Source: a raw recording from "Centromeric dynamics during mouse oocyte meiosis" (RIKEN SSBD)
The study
Confocal time-lapses of mouse oocytes in meiosis, concerning SUMO, PIAS ligases, Sgo2 and PP2A at centromeres, and centromeric cohesion.

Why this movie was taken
It is one of several recordings of oocytes expressing dominant-negative PIAS (a SUMO ligase) tethered to kinetochores by CENP-C. Going by the construct names, the linker is a Rec8 fragment that is either cleavable, as here, or non-cleavable (nc) in the companion movies; Rec8 is a meiotic cohesin subunit cut by separase. The set presumably allows the two tethers to be compared. Left: fluorescence, maximum projection of 10 planes 2.6 µm apart; green is mNeonGreen on the fusion, magenta is H2B-mCherry (chromosomes). Right: transmitted light, middle plane only. Field 30 µm, 0.119 µm per pixel; 161 frames about 5.86 min apart, 0 to 937.1 min. The starting stage and any treatment times are not recorded. Whole-field jumps are probably microscope re-centring. Images are smoothed, with one fixed contrast per channel, so weak green may be mostly background; bleaching is uncorrected and 2 missing frames are black. The recording was not selected for its content.

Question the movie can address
How do the chromosomes behave over time in an oocyte expressing this fusion, and where and when, if at all, is the green signal detectable?

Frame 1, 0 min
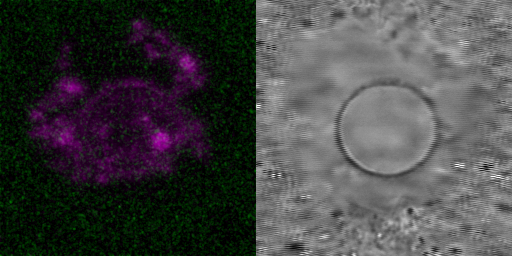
The oocyte is still in prophase I arrest, with its nucleus, the germinal vesicle, apparently intact. In transmitted light a smooth nuclear area, distinct from the granular cytoplasm, surrounds a round nucleolus about 11 µm across. H2B-mCherry shows chromatin that has not condensed into separate bivalents: it is spread as faint strands and haze, partly outlining the nucleolus, with a few brighter clumps that are probably chromocentres, where mouse pericentromeric heterochromatin clusters.

In normal meiosis I, the nuclear envelope breaks down, bivalents condense and align on a spindle, and separase cleaves Rec8 along chromosome arms so that homologues part. Sgo2 recruits PP2A, which keeps centromeric Rec8 dephosphorylated and resistant to separase, holding sister chromatids together until meiosis II.

Here CENP-C should bring the dominant-negative PIAS to centromeres, testing whether local SUMO ligation matters there. The Rec8 linker presumably lets separase release PIAS at anaphase, whereas the non-cleavable version would keep it in place.

The mNeonGreen fusion forms no centromeric foci yet. Its channel shows only fine speckle, including where there is no chromatin, so this is probably background; the fusion may be scarce, not yet made, or too dispersed to detect.

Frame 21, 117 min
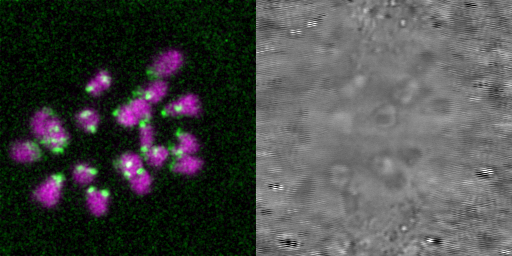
The oocyte has resumed meiosis and entered prometaphase I. Nuclear breakdown falls between about 59 and 64 min: at 53 min the nuclear rim is distinct and the nucleolus still about 11 µm across, at 59 min the nucleolus has shrunk to about 8 µm inside a fainter but still smooth nucleus, and by 64 min both rim and nucleolus are gone. This is expected as Cdk1 activity rises, dismantling the lamina and nucleolus and driving condensin-dependent compaction. H2B-mCherry first gathers into clumps, then resolves by 117 min into about 17 distinguishable bodies, probably most of the 20 bivalents with some overlapping. They have spread apart without aligning, probably pushed by newly forming microtubules, which are unlabelled.

The fusion becomes detectable with breakdown: no foci at 59 min, faint ones at 64 min, clear ones at 70 min, and a plateau by about 100 min. Many bivalents now carry discrete spots, often paired and near chromosome ends, as expected for telocentric mouse centromeres. So fast a rise, starting exactly at breakdown, favours recruitment of existing protein over gradual synthesis, perhaps through lost nuclear exclusion or Cdk1-enhanced CENP-C binding. Compaction may help concentrate the signal, but H2B-mCherry brightens only about 1.5-fold meanwhile, so it is unlikely to be the whole cause.

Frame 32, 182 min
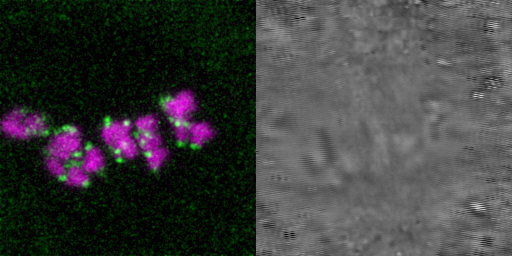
The bivalents are gathering from their scattered prometaphase arrangement into a band, as expected while microtubules organise the spindle, which is unlabelled. Until about 141 min they mostly change places while staying dispersed; by 152 to 158 min they lie around a chromosome-poor centre, and by 170 to 182 min they have closed up into a crooked row. Its breadth is about 11 µm, against roughly 20 µm before, while its length stays near 25 µm.

In other mouse oocytes, chromosomes form such a belt around the early spindle before congressing. This could be that belt seen edge-on, but the projection cannot show the spindle axis. The row is clumped, so this is not a metaphase plate.

The fusion stays on discrete foci at bivalent ends, some on opposite edges of the row, perhaps homologous kinetochores beginning to biorient. No homologues visibly part, and the persistent foci fit a linker still intact before separase activation, without proving it. Gathering has therefore proceeded with the fusion at centromeres.

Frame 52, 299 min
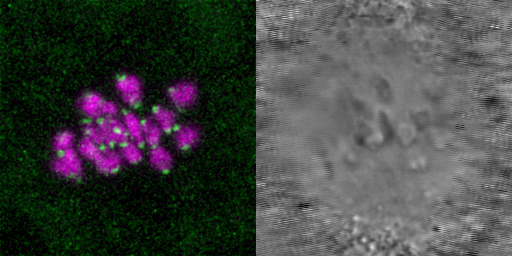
The bivalents are probably biorienting on a spindle that is becoming bipolar, but they have not finished congressing. At 199 min the row opens into a loop with few chromosomes at its centre, supporting the earlier idea of a belt seen edge-on; a tilting spindle or moving bivalents could explain this. The centre fills by 223 min, and by 240 min many bivalents are elongated and roughly parallel, with fusion foci at opposite ends. That fits homologous kinetochores pulled towards opposite poles while arm cohesion and chiasmata resist, placing the likely spindle axis across the band.

From 240 to 299 min the group shortens from about 21 to 17 µm, but bivalents remain at different levels along that axis, so this is still prometaphase I. In other mouse oocytes, stable attachments also take hours to form.

No homologues part. Foci persist at bivalent ends but are dimmer overall, at roughly two thirds of their early prometaphase contrast, while H2B-mCherry is steady. Depth is therefore a poor explanation; bleaching or gradual turnover at centromeres is likelier than tether cleavage, which should await separase. The fusion has not prevented apparent biorientation of many bivalents; without a control, any delay cannot be judged.

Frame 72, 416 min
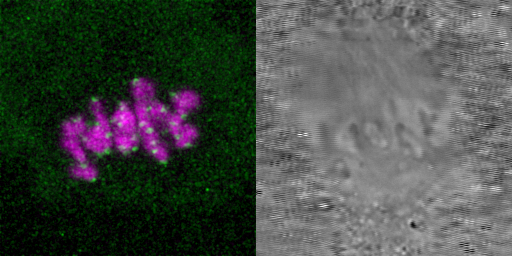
Biorientation appears to be strengthening, but congression is still incomplete. By 398 to 416 min more bivalents look stretched and lie roughly parallel, slanting across the band, with fusion foci at or near their ends, as expected when opposed kinetochore pulling is resisted by chiasmata and arm cohesion. In transmitted light, faint striations run in a similar direction through the granule-free zone around the chromosomes. These are probably spindle fibres, supporting the spindle axis proposed earlier.

The band barely tightens, staying about 16 to 17 µm long, because bivalents keep shifting along that axis. One stands clear of the group at 346 min and again at 375 min, when it has foci at both ends, yet none is so isolated on that side at 398 min, while another protrudes on the opposite side at 416 min. Such excursions probably reflect unbalanced pulling or attachments still being corrected.

No homologues separate. Foci persist but have faded steadily, to about half their prometaphase contrast, while H2B-mCherry holds and the diffuse cytoplasmic mNeonGreen signal rises slightly. A loss this slow, hours before anaphase, points to bleaching or turnover of the centromeric pool, not separase. Roughly 5.5 to 6 h after nuclear breakdown this need not be a delay: anaphase I in other mouse oocytes usually comes later.

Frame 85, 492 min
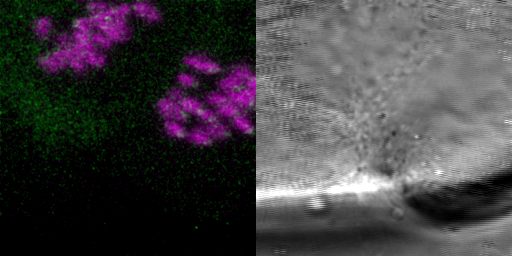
The oocyte has entered anaphase I, about 7 h after nuclear breakdown, an ordinary time for mouse oocytes. Until 480 min the homologues stay joined while the bivalents swing to a new direction and become more parallel; the spindle striations turn with them, so the whole spindle has rotated. The cell edge enters the field at 480 min, probably because the spindle is nearing the cortex.

By 486 min the homologues have parted into two sets about 12 µm apart, so the split takes less than one 6 min interval. One small body trails roughly midway between them at their edge; by 492 min the sets are about 16 µm apart and none visibly lags, although both are cut off by the field edge. Separase has presumably cleaved arm Rec8, letting spindle forces part the homologues. The surface notch between the groups is probably the furrow beginning polar body extrusion.

Fusion foci weaken by about a third between 480 and 486 min, and further by 492 min. In other mouse oocytes separase cuts most of its substrate just before polar body extrusion [PMC8280194], so linker cleavage fits the timing. However, H2B-mCherry also dims by about a fifth, and companion oocytes with the non-cleavable linker dim as strongly at this stage. Depth, or sister kinetochores resolving into weaker spots, could therefore explain it. The fusion did not prevent homologue separation.

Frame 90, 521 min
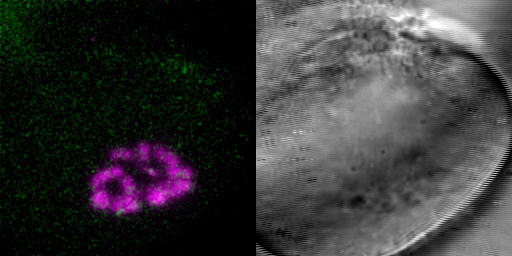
The oocyte is completing anaphase I and dividing its cytoplasm, probably extruding the first polar body. The two chromosome sets move from about 16 to roughly 25 µm apart by 515 min, presumably by spindle elongation, and one has left the field by 521 min. Membrane-like folds appear between them from about 510 min, and by 521 min the remaining set lies in a smooth, rounded compartment bounded by a strongly curved cell edge. This supports the earlier furrow reading. The compartment is probably the polar body, although the rest of the oocyte is out of view and abscission cannot be judged.

The retained set stays condensed and draws into a compact double loop about 12 µm across, with no chromatin bridge visible behind it. Faint fusion foci remain on some of these chromosomes, and until 515 min they are at least as visible here as on the departing set. H2B-mCherry recovers most of its brightness by 521 min while the foci stay weak, so some centromeric signal has probably gone. Partial linker cleavage could explain this, though bleaching, depth and sister kinetochores resolving into weaker spots remain alternatives.

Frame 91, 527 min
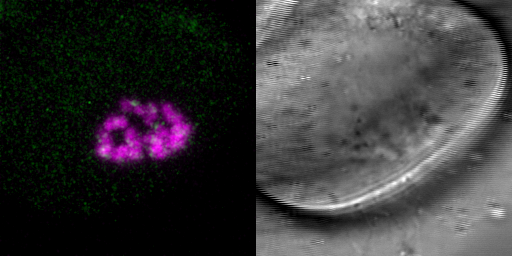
The chromosome set in the presumed polar body has probably reached the end of its poleward travel and is settling into late anaphase or telophase I. It and the cell edge shift together by about 5 µm, which is re-centring, so the set keeps its distance of roughly 4 to 5 µm from the cortex. H2B-mCherry still shows the double loop, perhaps drawn in slightly from about 12 to 11 µm, with the larger loop filling in. The chromosomes stay condensed and show no sign of nuclear reformation, which mouse oocytes normally skip between the two divisions.

Fusion foci on several chromosomes are slightly brighter than at 521 min, and so is H2B-mCherry. Part of the dimming seen since anaphase onset was therefore probably depth or focus, not loss of fusion, which weakens it as evidence for separase cleavage. The remaining foci could be uncut linker. Diffuse green speckle stops roughly at the cell edge, so it is partly cytoplasmic, not only detector noise; released fusion may contribute, but so may autofluorescence.

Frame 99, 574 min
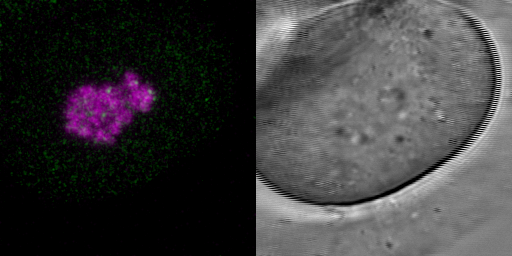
The chromosomes in the presumed polar body have coalesced and drawn inward, probably as the anaphase spindle stops holding them near the cortex. The double loop shortens by 545 min and its gaps close by about 556 min. The near side of the set then recedes from roughly 4 to 7 µm from the cell edge by 574 min. A small cluster of chromosomes protrudes from the main mass, which is about 8 µm across.

After 556 min H2B-mCherry becomes dimmer and more even, and individual chromosome outlines are harder to see. This may be early decondensation, which can happen in mouse polar bodies, but the set could instead be turning face-on, with bleaching or depth adding to the dimming. Its lobed outline gives no evidence of a re-formed nucleus.

The compartment becomes rounder, supporting the polar body reading, although abscission is still out of view. Fusion foci brighten until about 545 to 550 min, to roughly four fifths of their contrast just before anaphase, then weaken by 574 min as H2B-mCherry dims too. Much fusion therefore stayed on these centromeres through anaphase, unless packing overlaid their signals or fresh fusion rebound. Either separase spared many linkers, or much of the earlier dimming was optical.

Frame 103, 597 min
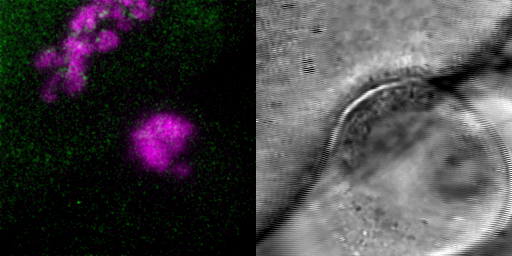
The two daughters of meiosis I now differ: the oocyte keeps separate condensed chromosomes, as expected on entry into meiosis II, while the presumed polar body packs its set into one mass. Some chromosomes string out from the polar body set at 580 to 586 min, unless these are oocyte chromosomes overlapping in projection. By 592 min the set is a compact ball about 7 µm across with one small outlier. The oocyte set returns to view, mostly through re-centring, as an irregular band beyond the boundary between the cells, not yet a metaphase II plate. That boundary now looks continuous, supporting polar body formation without proving abscission.

H2B-mCherry in the ball is bright again, so the earlier dimming was weak evidence for decondensation.

Fusion foci mark several oocyte chromosomes but are faint and sparse in the polar body, with under half the contrast. H2B-mCherry is brighter in the polar body, so simple depth does not explain the difference, although crowding in the ball may blur its foci. Just after anaphase this set's foci were at least as visible as the oocyte set's, so the asymmetry is new. The polar body may be losing fusion from its centromeres, for instance as kinetochores are dismantled, while the oocyte retains or reloads it.

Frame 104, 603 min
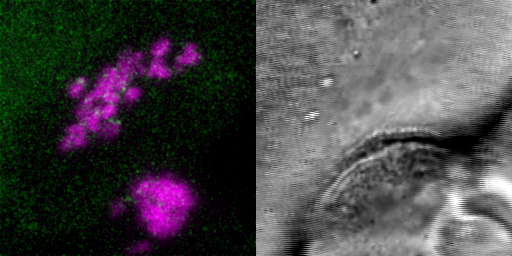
The oocyte is in early meiosis II or just entering it, with its chromosomes condensed but not yet gathered on a plate. Re-centring by about 7 µm accounts for most of the movement and brings what looks like the whole oocyte set into view: a ragged band roughly 21 µm long and 5 to 6 µm wide, parallel to the division boundary, with several chromosomes apart from the rest. This is probably the prometaphase state before a new spindle congresses them. Overlap prevents telling paired sister chromatids from single ones, so centromeric cohesion cannot be judged.

Fusion foci remain on several oocyte chromosomes without a clear rise, so retained linker and reloading both stay possible. The polar body set is still a ball about 7.5 µm across, now with two small outliers, suggesting rotation or incomplete clustering. One faint focus lies beside an outlier, so this set has not lost all its fusion.

A dark gap between the two cell surfaces is now clearer, further supporting separation, though not proving abscission.

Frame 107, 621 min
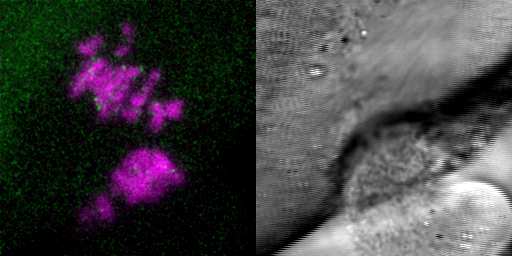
The oocyte is in prometaphase II and its chromosomes are probably coming under the control of a new spindle. The ragged band breaks up by 615 min into a scatter of roughly a dozen distinguishable bodies, some of them overlapping groups. By 621 min most have regathered into a band running roughly across the old one, with several elongated and nearly parallel. Faint striations in the adjacent cytoplasm run in a similar direction and are probably spindle fibres. Together these suggest microtubules are aligning the chromosomes, though spindle turning could add to the change. Two or three outliers show that congression is incomplete.

Sparse fusion foci persist on the oocyte set, some near its edges. They do not show sister kinetochores clearly enough to establish biorientation or cohesion.

The polar body set remains a compact mass with a growing side cluster, so its packing is incomplete. A rounded, textured area in transmitted light coincides with the mass. This could be a forming nucleus, or simply dense chromatin.

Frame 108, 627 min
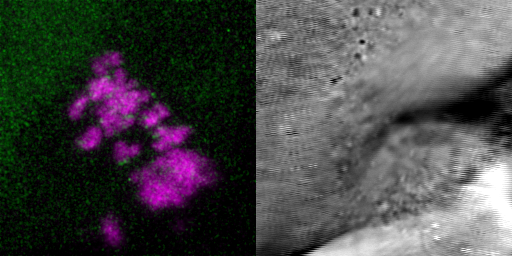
The oocyte is still in early prometaphase II, and its chromosomes are not stably held on a plate. Within one interval the band loosens: a main group remains, while about five bodies or small clusters stand apart, mostly toward the polar body. Several of these, like chromosomes in the main group, still slant in the direction they shared at 621 min, so some common orienting influence, probably spindle fibres, persists even though positions along it are not held. Attachments are probably still transient, although a turning spindle could also open up the projected band. Striations are less distinct, but a smooth, granule-poor zone persists.

Some outlying chromosomes now overlap the boundary in projection and nearly touch the polar body set. They probably lie at a different depth, since the boundary is seen only in the middle plane, but their cell of origin is uncertain.

Fusion foci sit at the edges or ends of several oocyte chromosomes, now easier to see because these are separated, and their contrast has not changed, so reloading need not be invoked. The polar body mass stays about 7 by 10 µm, with its side cluster farther away, so packing remains incomplete.

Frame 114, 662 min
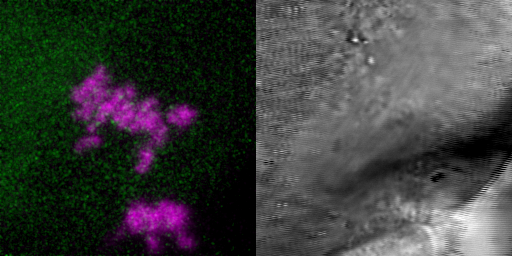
The oocyte's chromosomes are congressing again in prometaphase II, this time more persistently. At 633 min the outliers near the polar body gather into a loose trail, and by 638 to 644 min they join the main group in a slanting band. At 650 to 656 min several elongated chromosomes lie roughly parallel across it, in a direction similar to faint striations in the smooth zone, probably spindle fibres. By 662 min the band is about 14 µm long, with three chromosomes still off it, so this is not yet metaphase II.

The band separates from the polar body set by about 3 µm, so the outliers of uncertain origin at 627 min were probably the oocyte's.

Sparse fusion foci persist but do not resolve sister kinetochores. The band's persistence argues against wholesale premature sister separation, without proving cohesion intact.

The polar body set loses sight of its detached cluster and becomes lobed, with protruding chromosomes, weakening the idea of a forming nucleus.

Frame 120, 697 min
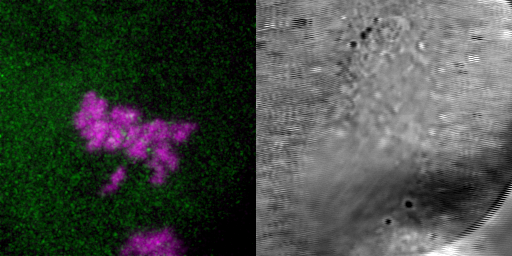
The oocyte remains in prometaphase II: its chromosomes are held together as a group, probably by a bipolar spindle, but individual ones still move on and off the band. By 674 min several elongated chromosomes lie nearly parallel, slanting across the band, and three project toward the polar body. These are drawn in by 685 min, one chromosome protrudes on the opposite side at 691 min, and another stands off the polar body side at 697 min. Such excursions to both sides resemble those of meiosis I and probably reflect attachments still being corrected. Striations in the smooth zone keep a similar direction, supporting a lasting spindle axis, yet the band stays about 14 µm long.

A few faint fusion foci remain, without clear gain or loss. The group's persistence still argues against wholesale sister separation, although sisters cannot be resolved.

The polar body set extends chromosome-like arms until at least 691 min, further weakening the idea of nuclear reformation; by 697 min much of it is out of view.

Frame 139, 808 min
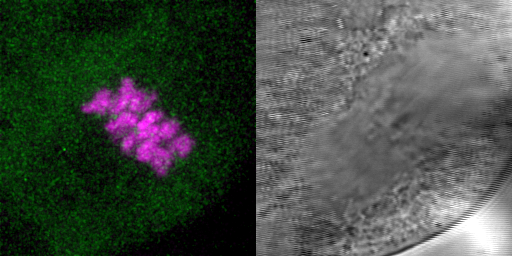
The oocyte is building a metaphase II plate within a well-formed spindle, but its chromosomes are not yet held there securely. Up to four chromosomes or small clusters still leave the band: two lie on the polar body side at 715 min, one on the opposite side at 732 min, and one back on the first side at 773 min. Late excursions go both ways within one interval: a body lies about 7 µm from the plate's axis on the first side at 797 min, and one about 5 µm off on the other side at 802 min. None stands clear at 808 min, a pause too short to call stable alignment. The plate stays about 13 to 14 µm long.

In transmitted light, a striated, granule-poor zone extends on both sides of the plate, roughly perpendicular to it and parallel to the nearest cell edge. This strongly supports a bipolar spindle, probably lying parallel to the cortex as in other mouse eggs.

Most chromosomes stay near the equator of this spindle, as linked sister kinetochores pulled to opposite poles would, so enough centromeric cohesion probably survived anaphase I, although sisters are unresolved. Fusion foci are now hard to distinguish from background. Their contrast has slipped only slightly, while the diffuse mNeonGreen signal in the oocyte has risen severalfold since early meiosis II, so they are partly being masked. With no anaphase, separase need not be invoked.

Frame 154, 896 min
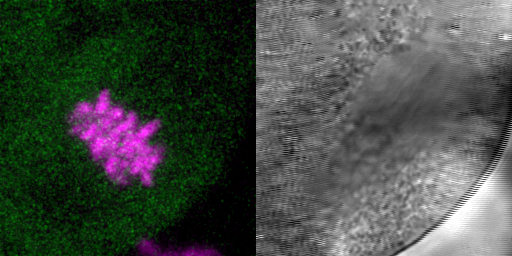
The oocyte has not yet settled into a stable metaphase II: at least two chromosomes or small clusters lose balanced attachment and move toward the same pole. One briefly lies off the plate at 814 min, but the plate looks orderly at 820 min. By 838 min two bodies, one rounded and one elongated, stand off the side away from the upper striations. The elongated one travels farther, lying about 12 µm from the plate's axis and near the presumed spindle pole at 855 to 861 min, then is no longer apart at 867 min. It may have been pulled back within one interval or have left the imaged depth. The rounded one hovers about 5 to 7 µm from the axis, trails into the group at 873 min and is no longer apart at 879 min, so this body was probably recaptured.

The striations keep their axis, so the spindle persists while attachments are probably corrected. Recapture favours still-joined sisters, but chromatids are unresolved and local cohesion weakness cannot be excluded.

At 896 min the group is about 14 by 7 µm, no tighter, with several elongated chromosomes projecting from it. No anaphase II occurs, as expected of an unfertilised egg. Fusion foci are barely distinguishable from background.

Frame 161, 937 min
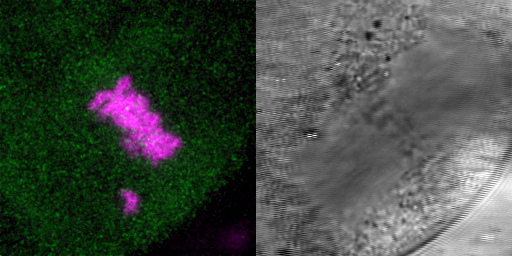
The oocyte's metaphase II plate finally tightens, yet at least one chromosome escapes it again. Order is first lost: at 902 to 908 min the group opens up, with elongated chromosomes projecting toward both poles and an arm trailing toward the lower one. By 925 min they have been drawn into a compact plate, narrowing from about 7 to 5 µm. Clear striated halves now flank it, roughly parallel to the cortex, strongly supporting a bipolar spindle. Polar body chromatin, back in view, lies outside the oocyte's curved edge, as expected of a separate cell.

At 931 min a small body leaves the plate, and by 937 min it lies about 7 µm poleward of the plate's axis, on the same side as the 838 to 867 min excursions. One weakly attached chromosome may be failing repeatedly, or this may be a single chromatid, which could not biorient. Its projected area, about 5 µm², is like that of chromosomes seen apart at 615 min, which mildly favours a joined sister pair. No matching body appears on the other side, but a partner could hide in the plate.

Most chromosomes stay together without anaphase II, so wholesale cohesion loss is unlikely. Fusion foci remain hard to distinguish from background.

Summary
In meiosis I, bivalents stay joined until separase cleaves arm Rec8; protected centromeric cohesin should then hold sister chromatids together through metaphase II. This oocyte begins in prophase I arrest (0 min). Nuclear breakdown comes at about 59 to 64 min, chromosomes resolve into separate bodies by 117 min, and bivalents gather into a band by 182 min. From 240 to 480 min many appear bioriented, with fusion foci at opposite ends (416 min), but they keep shifting along the presumed spindle axis. Homologues part between 480 and 486 min; one body trails between the sets at 486 min but none visibly lags by 492 min. A polar body probably forms from about 510 min.

The two daughters then differ: polar body chromatin packs into a mass, while oocyte chromosomes stay condensed (597 min), scatter and regather (621 to 662 min). They build a plate, apparently on a bipolar spindle, by 808 min. Chromosomes or small clusters leave it toward either pole before that (732, 773, 797, 802 min) and toward one pole later (838 to 867 and 931 to 937 min). No anaphase II occurs.

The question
Partly answered. Chromosome behaviour is clear: homologues separate at 480 to 486 min, and most of the oocyte's set stays together through an unstable metaphase II (808 to 937 min). The fusion shows no foci at 0 to 59 min. Faint foci appear at 64 min, peak at bivalent ends, probably centromeres, by about 100 to 120 min, then fade steadily to under half that contrast by 480 min while H2B-mCherry holds. They dim further at anaphase I, by about half by 498 min, then partly recover in the polar body set (545 to 550 min). Foci persist in the oocyte (597 to 697 min) and are barely distinguishable after about 808 min, partly because diffuse mNeonGreen rises.

None of this demonstrates linker cleavage. In two non-cleavable companion oocytes, foci fade at a similar pace and dim about as much at anaphase I; a cleavable oocyte that never entered anaphase fades likewise. Bleaching, turnover, depth and sister kinetochores resolving could all contribute. Effects on SUMO or cohesion need oocytes without the fusion.

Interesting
1. Chromosomes or clusters repeatedly leave the metaphase II plate, at first toward both poles and from 838 min toward one. At least one is recaptured by 879 min; another is out at 937 min. They could be weakly attached sister pairs or separated chromatids; their size mildly favours pairs. The excursions are clear, their identity unknown. Similar strays occur in a non-cleavable and another cleavable companion, so they are not specific to linker cleavage. Chromosome spreads counting kinetochores, including oocytes without the fusion, would test this.

2. Foci outlast anaphase I in both sets. The polar body set's are at least as visible until 515 min and bright at 545 to 550 min, but by 597 min have under half the oocyte's contrast, although its H2B-mCherry is brighter. This could reflect kinetochore disassembly in the polar body, or retention or reloading in the oocyte. Persistence is secure; the cause of the asymmetry is open, because crowding can blur foci. An independent kinetochore marker and photobleaching after anaphase would help.

3. Foci appear abruptly at nuclear breakdown and plateau within about 40 min. Lost nuclear exclusion or Cdk1-enhanced CENP-C binding could recruit existing protein; compaction may add, but H2B-mCherry brightens only about 1.5-fold. The onset also accompanies breakdown in companion oocytes. Timing is firm, mechanism open. Cdk1 inhibition, untethered mNeonGreen and CENP-C alone could distinguish these.

